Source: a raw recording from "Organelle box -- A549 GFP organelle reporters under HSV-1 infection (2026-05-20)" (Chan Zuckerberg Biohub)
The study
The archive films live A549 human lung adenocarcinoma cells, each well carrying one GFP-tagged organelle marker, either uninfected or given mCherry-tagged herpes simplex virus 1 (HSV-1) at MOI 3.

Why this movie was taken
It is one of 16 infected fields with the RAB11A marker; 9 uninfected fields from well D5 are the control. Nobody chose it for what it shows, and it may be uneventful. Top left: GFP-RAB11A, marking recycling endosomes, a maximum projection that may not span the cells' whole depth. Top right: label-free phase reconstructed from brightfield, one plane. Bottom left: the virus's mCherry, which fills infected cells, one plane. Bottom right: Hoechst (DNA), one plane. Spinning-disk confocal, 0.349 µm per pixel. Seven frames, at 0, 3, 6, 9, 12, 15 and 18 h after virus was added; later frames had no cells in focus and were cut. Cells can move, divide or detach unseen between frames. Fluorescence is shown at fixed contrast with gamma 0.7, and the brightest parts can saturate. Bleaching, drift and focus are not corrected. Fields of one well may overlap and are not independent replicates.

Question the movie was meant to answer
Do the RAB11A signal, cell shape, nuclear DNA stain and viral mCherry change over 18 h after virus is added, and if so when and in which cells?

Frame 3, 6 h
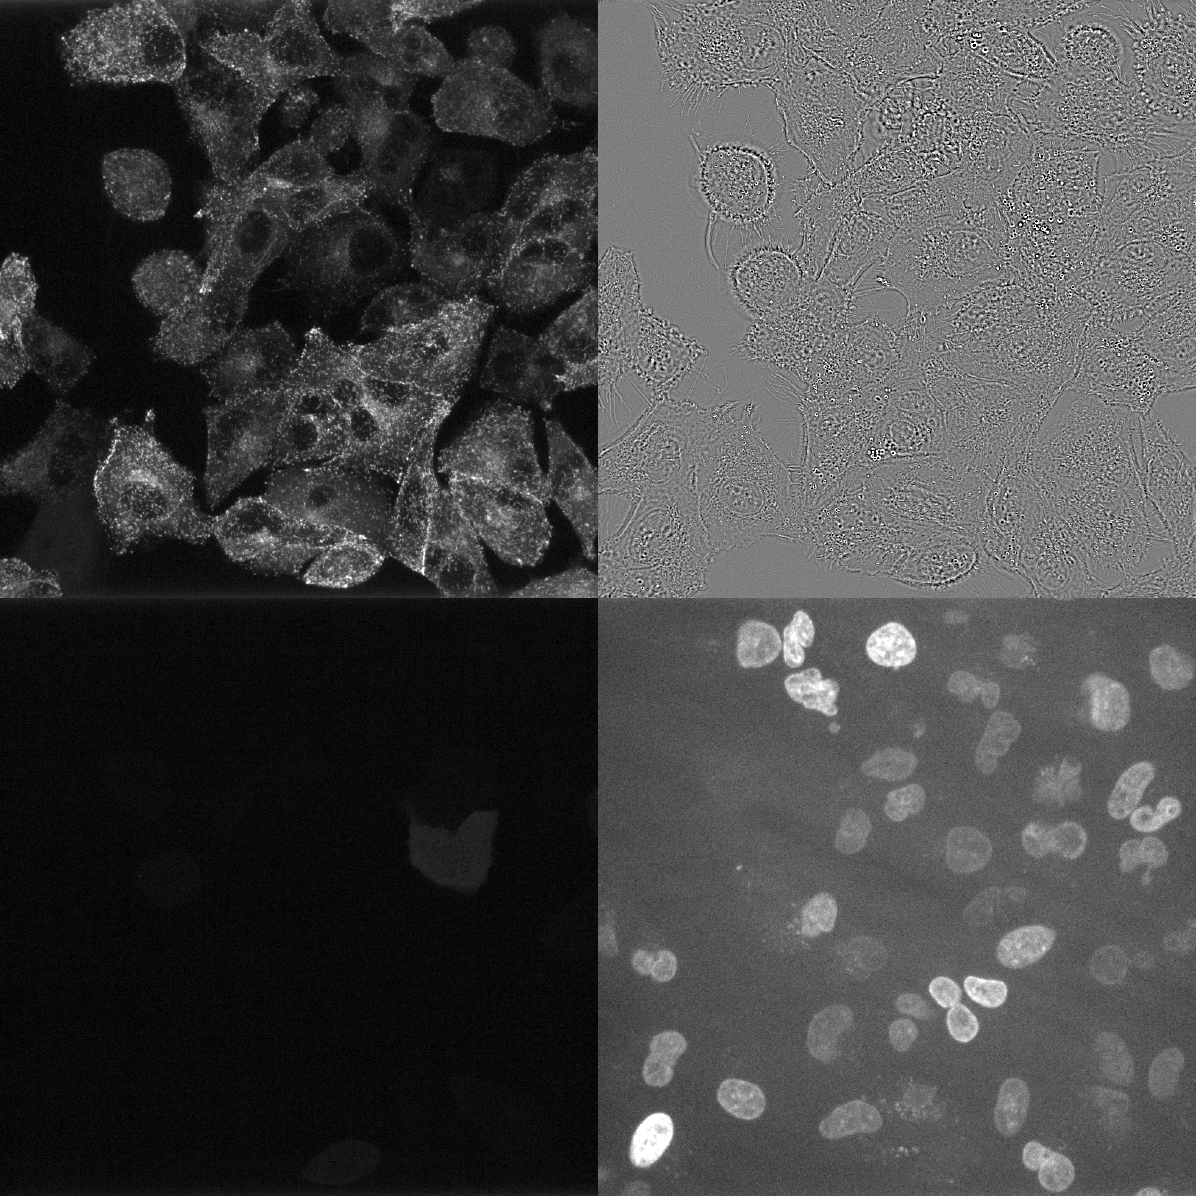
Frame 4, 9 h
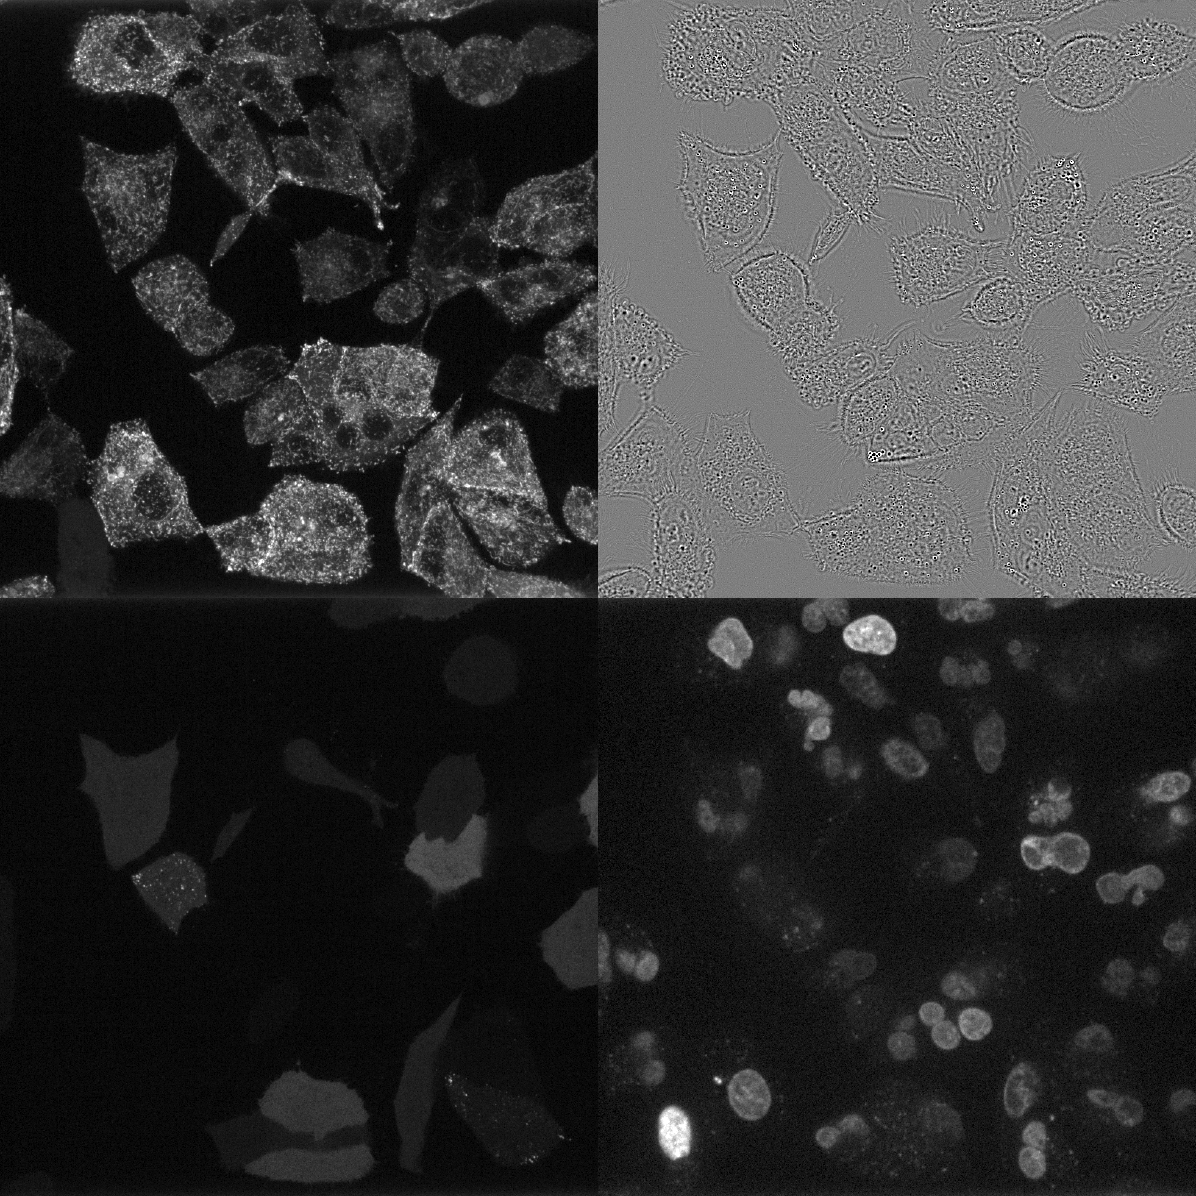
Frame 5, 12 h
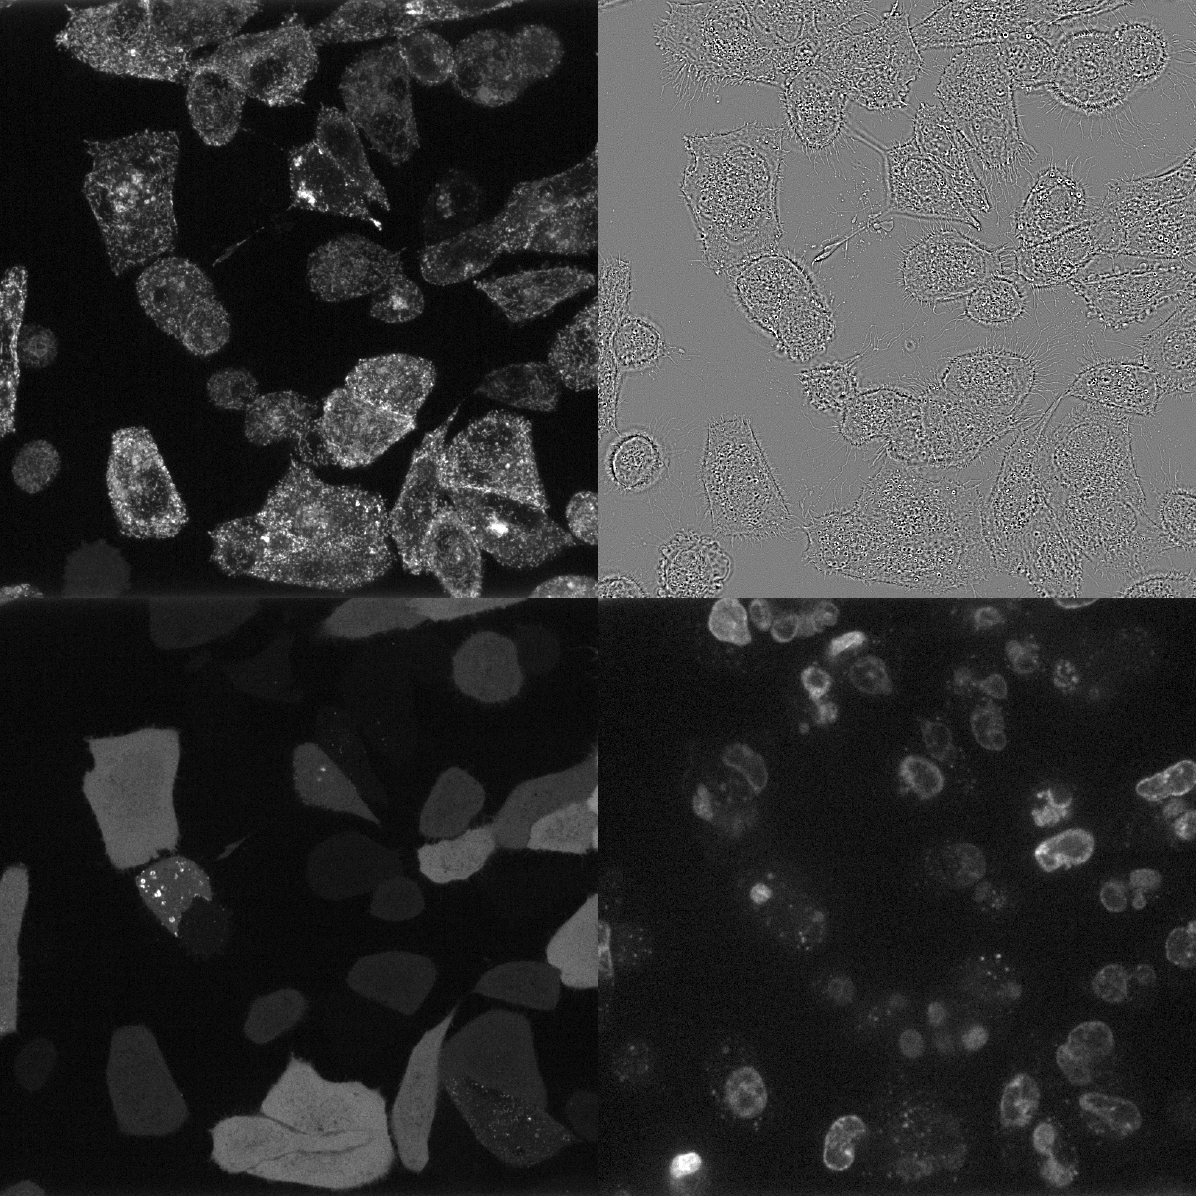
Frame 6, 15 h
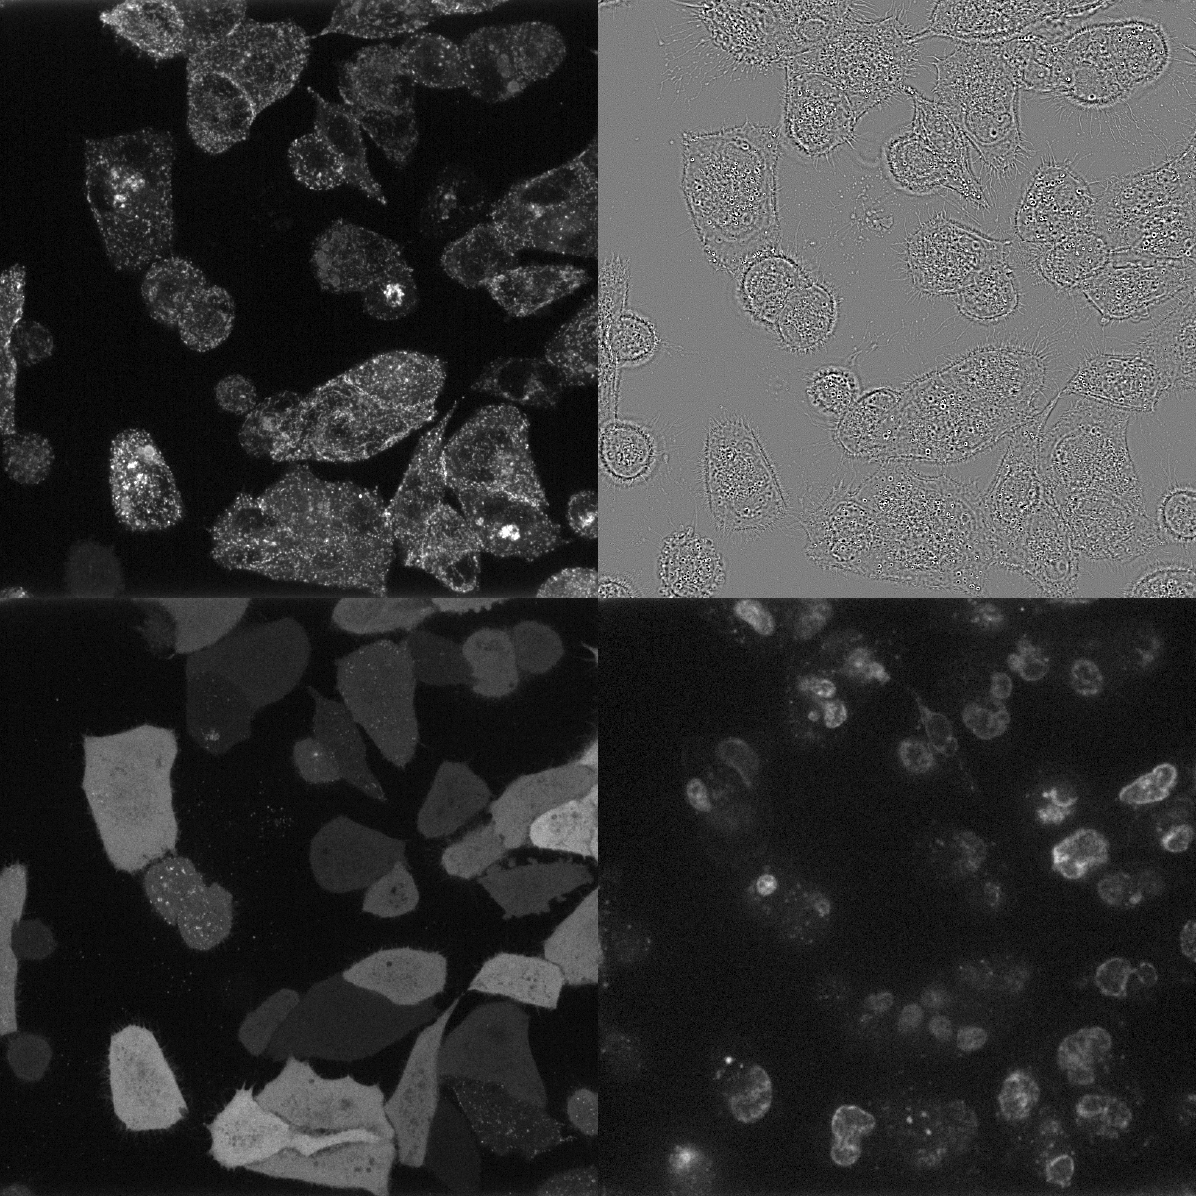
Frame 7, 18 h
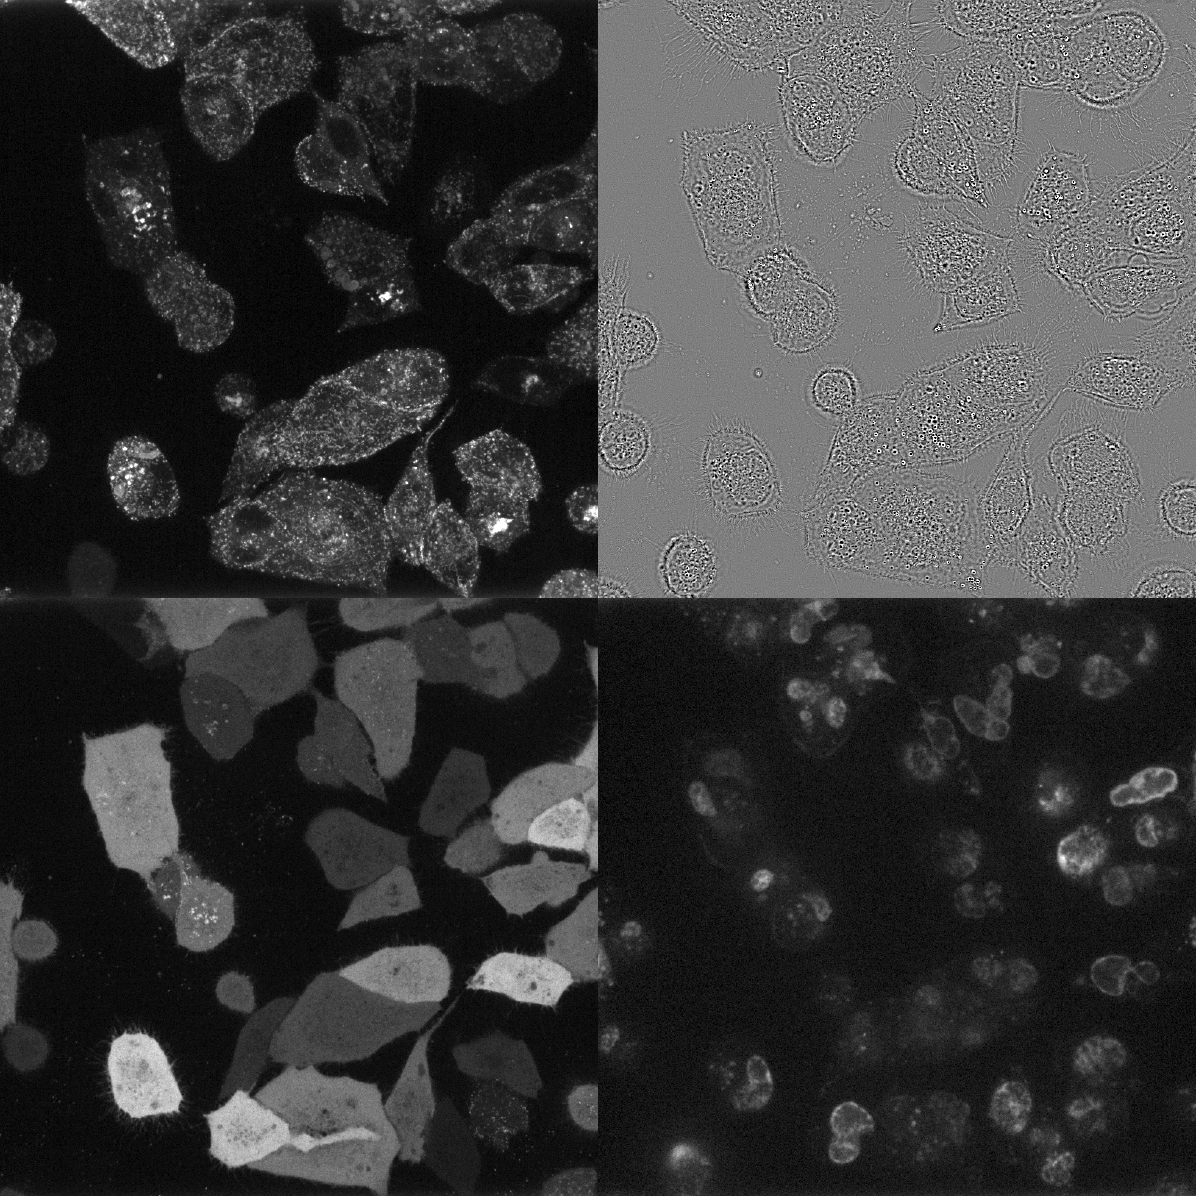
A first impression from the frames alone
RAB11A gathers into coarse foci in a subset of infected cells, and in one cell the focus coincides with holes in cytosolic mCherry. Seen: RAB11A changes from fine puncta to coarse bright clusters from 12 h. In the small cell the focus intensifies by 15 h and overlies dark holes in mCherry. Both weak and strong expressers cluster, one cell loses its cluster when it rounds, and many strong expressers stay punctate. Established: HSV-1 takes its final envelope on cytoplasmic membranes, and knockdown work implicates endocytic tubules and RAB11. Inference: a RAB11A-coated compartment large enough to exclude cytosol may form transiently, as a swollen recycling vacuole, a virus-altered or assembly membrane, or a stress vacuole. Lack of correlation with reporter level suggests that infection stage or membrane state controls it, rather than viral expression alone.

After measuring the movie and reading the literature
Recycling endosomes clump in some herpes-infected cells
In four fields of one well of herpes-infected lung cells, membranes that recycle material to the cell surface formed dense clumps in some cells by 12 to 15 hours, more often than in two uninfected fields, but the infected cells also shrank, so the cause is not separated from cell shape.

The first reader saw RAB11A, a marker of recycling endosomes, gather into coarse foci in some infected cells, with dark holes in viral mCherry beneath one focus. Two tests came out weak. A comparison of compact isolated cells found no infected-uninfected difference (p=0.92), with only two uninfected cells. Depth matching cannot be run, because GFP is a projection and mCherry one plane.

The clusters are visible. In the named cell RAB11A was dispersed at 9 h and concentrated at 12-18 h, while its periphery lost about half its signal. The wider sum fell again at 18 h. Across four infected fields of one well a ratio-based count found 20 clusters at 15 h and 33 at 18 h, against 2 and 2 in two uninfected fields. At 12 h the fields are not clearly separate from earlier times. An absolute-threshold count, which includes bright edges, rises clearly in only one of four infected fields. Overall GFP also declines, which favours ratio measures. So the clustering is real in individual cells, but its size across fields depends on the measure.

The hole overlap is supported in the named cell at 15 h: mCherry is 17% lower in the focus and the anticorrelation exceeds 99% of shifted registrations. At 18 h it does not stand out (8%), and the holes lie beside the focus. In four fields 21 of 56 focus measurements at 15 and 18 h show mCherry below 95% of the surround, so most do not. Vesicles or vacuoles crowded into the same region would suffice. A RAB11A-walled vacuole is not shown.

The leading explanation, at about 60%, is that infection collects recycling endosomes near the nucleus. The nearest opened paper shows this for early endosomes and lysosomes in HSV-1-infected fibroblasts, with later dispersal. Another shows Rab11 accumulation in infected RPE-1 cells. Tomography shows more, smaller juxtanuclear vesicles. What remains new is 3-hourly live imaging with this marker in A549.

Shape is the main rival. Infected cells retract while controls spread, and a maximum projection of a thicker cell can stack separate endosomes into one clump. Some rounded infected cells without clusters, and one that lost its patches on rounding, argue against shape alone, but were not counted systematically. Clusters occur near weak and strong mCherry; independence from reporter level was not tested. Cause, cargo and a role in assembly are untested.

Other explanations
1. Retraction or rounding packs the normal pericentriolar compartment (about 25% as main cause). For: covered area in main falls from 3.92 to 2.48 x10^4 µm²; the two compact uninfected cells had peak ratios of 2.3 and 3.3, and infected compact cells had medians of 2.20 at 12 h, 1.95 at 15 h and 3.72 at 18 h. Against: several compact infected cells stay punctate (not counted), one cell loses patches on rounding. Not excluded.
2. Projection, focus, saturation or general GFP decline (about 10%). For: a maximum projection of a thicker, rounded cell stacks endosomes at different depths into one apparent clump; peaks saturate; the fall in mean GFP inflates ratios. Against: neighbouring cells in the same frame differ; contrast is fixed.
3. mCherry bleedthrough into GFP (about 5%). For: in main at 12 h, 7 of 8 measured foci have mCherry 1.22-1.62 times the surround, partly because of neighbours, and one clustered cell has punctate mCherry. Against: the named cell has less mCherry in its focus at 15 h (0.83), and clusters occur near almost no mCherry (0.012 and 0.019 at 18 h).
4. Holes are ordinary vacuoles, droplets or lysosomes near the cluster, perhaps at another depth (about 65% for the holes). For: holes also occur away from RAB11A foci; 35 of 56 focus measurements show no deficit. Against: 15 h overlap.
5. RAB11A-walled vacuole (about 10% for the holes). For: C-shaped GFP at 15 h. Against: one cell; 18 h overlap not beyond shifts (8%).
6. Dying cells: Hoechst specks near some foci could be DNA, dye in lysosomes or an adjacent nucleus; unresolved.

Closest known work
Nearest in pattern: PMC7948757 (opened). HSV-1 timestamp virus in human fibroblasts: early endosomes (Rab4a, EEA1) and lysosomes gather at the juxtanuclear gC-rich region in stages 2-3 and redisperse in stage 4. Its Fig. 3C caption suggests the same picture for Rab4a. Differs: early-endosome marker, other cell type; I saw no RAB11 in the passages returned, but did not read the whole paper.
Nearest in marker: PMC12346171 (opened). HSV-1 at MOI 1 in RPE-1, fixed at 24 h: Rab5 and Rab11 accumulate compared with uninfected cells. Differs: fixed, one time, drug study.
PMC9262197 (opened): more juxtanuclear vesicles in infected U2OS cells, mean width 802 falling to 632 nm; fits crowding more than general swelling.
PMC8262985 (opened): recycling membranes and Rab11 in HSV-1 envelopment; perinuclear membrane build-up after CHMP4C loss.
PMC4810254 (opened): review citing the Rab5/Rab11 tubule work (original not opened).
PMC6692634 (opened): only reference-list hits.
PMC10766366, PMC3447744 (not opened; search openings): cytomegalovirus assembly compartment.
Left as new: 3-hourly live images of GFP-RAB11A clustering in A549, one infected well; the holes are unexplained.

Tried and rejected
Absolute-threshold focus count: mixes in edges and ruffles; it did not support a general rise and is reported as counter-evidence, not dropped. The 99.9th percentile of local contrast at 18 h is 0.57, 0.62, 0.45, 0.76 in infected and 0.23, 0.29 in control fields, but early values overlap (infected 0.29-0.50, control 0.29-0.40 up to 6 h).
Isolated-cell comparison: null and underpowered; its mCherry correlations (5-7 cells) are not used.
Inside/surround mCherry: values up to 17 come from dim surrounds.
Automatic hole detection: found two holes in one cell and missed visible faint ones, so absence elsewhere does not count.
Not done: scoring each cell by mCherry onset; shape-matched controls with enough cells; counting nuclear position; opening the remaining infected and control fields.

